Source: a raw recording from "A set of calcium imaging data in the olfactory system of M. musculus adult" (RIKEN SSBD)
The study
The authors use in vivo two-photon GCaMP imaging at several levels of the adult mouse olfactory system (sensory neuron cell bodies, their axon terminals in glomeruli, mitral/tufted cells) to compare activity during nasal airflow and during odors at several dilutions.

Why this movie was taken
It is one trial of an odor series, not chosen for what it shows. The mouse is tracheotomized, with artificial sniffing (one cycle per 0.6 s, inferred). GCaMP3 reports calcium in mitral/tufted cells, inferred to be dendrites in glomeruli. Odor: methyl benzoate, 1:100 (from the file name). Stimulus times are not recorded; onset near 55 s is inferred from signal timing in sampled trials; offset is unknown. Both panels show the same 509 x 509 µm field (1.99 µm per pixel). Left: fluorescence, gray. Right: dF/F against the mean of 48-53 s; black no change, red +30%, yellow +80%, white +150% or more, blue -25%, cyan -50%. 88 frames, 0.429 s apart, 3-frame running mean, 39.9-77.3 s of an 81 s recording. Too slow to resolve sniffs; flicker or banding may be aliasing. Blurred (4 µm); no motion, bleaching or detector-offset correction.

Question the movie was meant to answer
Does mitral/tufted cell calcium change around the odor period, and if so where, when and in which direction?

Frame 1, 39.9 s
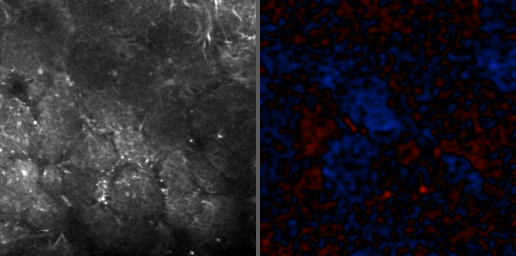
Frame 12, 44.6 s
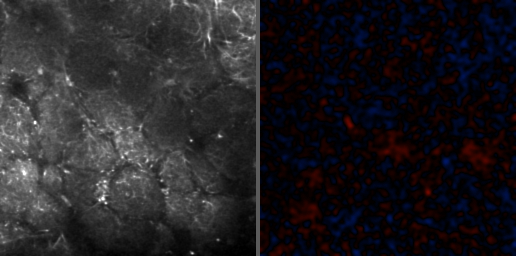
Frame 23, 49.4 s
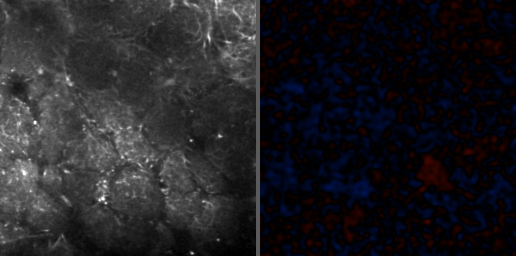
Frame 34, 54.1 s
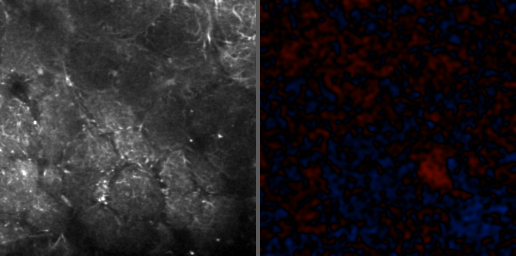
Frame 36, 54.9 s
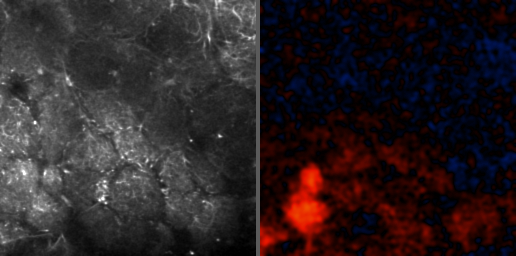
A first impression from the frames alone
The first pre-odor frame weakly previews the later odor suppression map. Seen: at 39.9 s the two central domains are modestly below reference, with outlines that closely match those suppressed at about 60 s. The edge domain is also low, while the elongated glomerulus that later stays excited is slightly above. Most of this pattern is gone by 40.8-41.6 s. The notes record the dip but do not link it to the odor map. Inference: glomeruli suppressed by methyl benzoate may belong to a co-fluctuating set that already shares a common input or inhibitory pool during airflow alone. The odor would then push the network along an existing mode. A less exciting reading is that any small focal displacement gives this same map. Another is that something before 39.9 s, such as the start of airflow, was still decaying. This is one frame, perhaps averaged over fewer raw frames.

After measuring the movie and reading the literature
First-frame "preview" is a poorly averaged sniff trough
The faint dark patches in the first frame are most likely an ordinary low point of a rhythm that fits the sniff cycle, visible because that frame appears to average two raw images instead of three; they resemble the odor map because the odor suppressed three glomerular regions that carry this rhythm strongly.

In the mouse olfactory bulb, air moving through the nose can rhythmically activate mitral and tufted cells without odor (PMC7378796). That rhythm is the best explanation of this finding, but the link to sniffing cannot be tested directly: no sniff trace, odor-free control, second sniff rate or earlier footage was available.

What is seen: in frame 1 the edge, upper and lower central domains are 4-8% below reference and the elongated glomerulus is 3.6% above. The frame correlates with the 60 s map at r=0.31, reached by 0 of 3000 shifted maps. The match appears in 2 of 3 movies: trial 3 has r=0.29, trial 2 has r=-0.01. The whole field moves at most 0.04 pixel.

Frame 1 differs from its neighbours in processing. Its noise is 1.23 times higher, as expected if the clip's first average holds two raw frames instead of three; both clip ends show this in 3 of 3 movies. A 0.6 s sniff sampled every 0.429 s appears as a 3.5-frame flicker. Three-frame averaging nearly hides it; two-frame averaging passes about 3.3 times more (calculated; 2.9-3.5 measured in the suppressed pixels).

The rhythm is present in 9 of 9 domain-trials, and a sinusoid predicts held-out frames there (r=0.83-0.94). Fitted to later frames only, it predicts -5.1% in the suppressed pixels of main frame 1 (-4.5% observed) and -4.2% in trial 3 (-4.3%). Removing it leaves r=0.04 and 0.09 with the odor map. Three of 32 other two-frame averages in main resemble the odor map as well or better, so frame 1 is not special.

Several measurements disagree. Trial 2 is overpredicted (-4.4 against -1.6%). The elongated glomerulus should fall in main but rises, and the textured glomerulus is mispredicted in all three movies. Whole-map agreement is modest (0.37-0.40), and 22-28% of arbitrary phases would do as well. A contribution from an earlier event remains possible.

Why a trough resembles suppression: the three suppressed domains carry a strong rhythm that fades during odor (0.079-0.095 to 0.015-0.022). Losing ongoing drive would darken the same places (inference). The excited textured glomerulus carries an equally strong rhythm, and slow residual correlations among the suppressed domains do not reproduce, so a special inhibitory mode is not needed.

That visible suppression depends on baseline activity is already noted in PMC6597857 and PMC13116878. The source paper could not be read. Verdict: a probable sniff alias exposed by edge processing; low interest. Drop the first and last frames of these clips.

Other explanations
1. Suppressed glomeruli form a private co-fluctuating inhibitory set that the odor drives further (about 4%). For: they fall together at the sniff rate, and the rise of the elongated glomerulus in main is unexplained by the sinusoid. Against: that rise occurs in 1 of 3 movies; the excited textured glomerulus has a rhythm of 0.073-0.108 at similar phase; slow residual correlations are inconsistent across trials (edge-upper 0.02, 0.47, 0.58; edge-lower -0.09, 0.01, 0.24; upper-lower 0.52, -0.34, -0.16).

2. Decay of an event before 39.9 s, such as airflow onset (about 5%). For: upper domain and edge are low in frame 1 in 3 of 3 movies, and the upper domain in trial 3 is the lowest of 33 two-frame means with a -4% residual. Against: deconvolved upper-domain frames in main swing -13, -2, +11, -5, -10, +8%. 0-39 s was not available, so this is not excluded.

3. Tissue motion (about 2%). Whole-field shift in main at most 0.04 px, and the rhythm fades inside suppressed glomeruli during odor. Local or axial motion, possibly in step with sniffing, not excluded separately.

4. Photon noise alone (about 1%). Frame 1 is noisier, but 0 of 3000 shifted maps match as well.

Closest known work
Nearest: PMC7378796 (opened, passages): sniff-locked baseline GCaMP6f signals in OSN terminals and mitral/tufted cells without odor, citing Iwata et al. 2017 for the same in population averages. Same: sniff-driven baseline rhythm. Differs: natural breathing, cell bodies for mitral/tufted cells; no comparison with an odor suppression map in the passages read. Left as new: only the explanation of this one clip frame, and an untested hint that suppressed glomeruli carry a strong rhythm.

PMC6597857 (opened, passages): artificial inhalation, mitral/tufted GCaMP6f; says that detecting suppression depends on baseline activity and that clean air alone can give phasic suppression. Same: the baseline-floor logic. Differs: 0.25 Hz, cell level.

PMC13116878 (opened, passages): uneven glomerular baseline map, partly airflow-driven, said to enable graded decreases to odorants ('Inhibited-glomeruli'). Differs: awake, ratiometric Twitch-2B basal levels rather than sniff rhythm.

PMC11908152 (opened, passages): two-photon mitral/tufted glomeruli with odor suppression and excitation in one field. Differs: about concentration.

PMC6230988 (abstract from search only): respiration aliasing in slow imaging; rodent fMRI.

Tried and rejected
- A single special preview event: 3 of 32 other pre-odor two-frame means match as well or better in main, 4 of 32 in trial 3.
- Whole-field displacement: at most 0.04 px in main.
- A slow decay from before 39.9 s: disfavoured by oscillating deconvolved frames, not excluded.
- A private slow mode of suppressed glomeruli: residual correlations not reproducible.

Could processing have made it? Yes, in part. The excerpt's shortened running mean exposes the rhythm in frame 1; slow sampling folds it; the reference (48-53 s) averages across it. Processing did not create the rhythm's domain shape.

Caveats: deconvolution inverts an assumed shrinking-edge mean (condition number 146) and could amplify error, so raw values are approximate and comparisons of other two-frame means depend on it. The 3.5-frame peak is already in the undeconvolved traces and frame 1 needs no deconvolution. The held-out frames share raw data with neighbours through the running mean, so 31 is not 31 independent tests. Colour decoding is monotonic but approximate (left panel against decoded dF/F r=0.95-0.98, slope 1.4-1.6). Boxes for excited glomeruli were placed by hand.

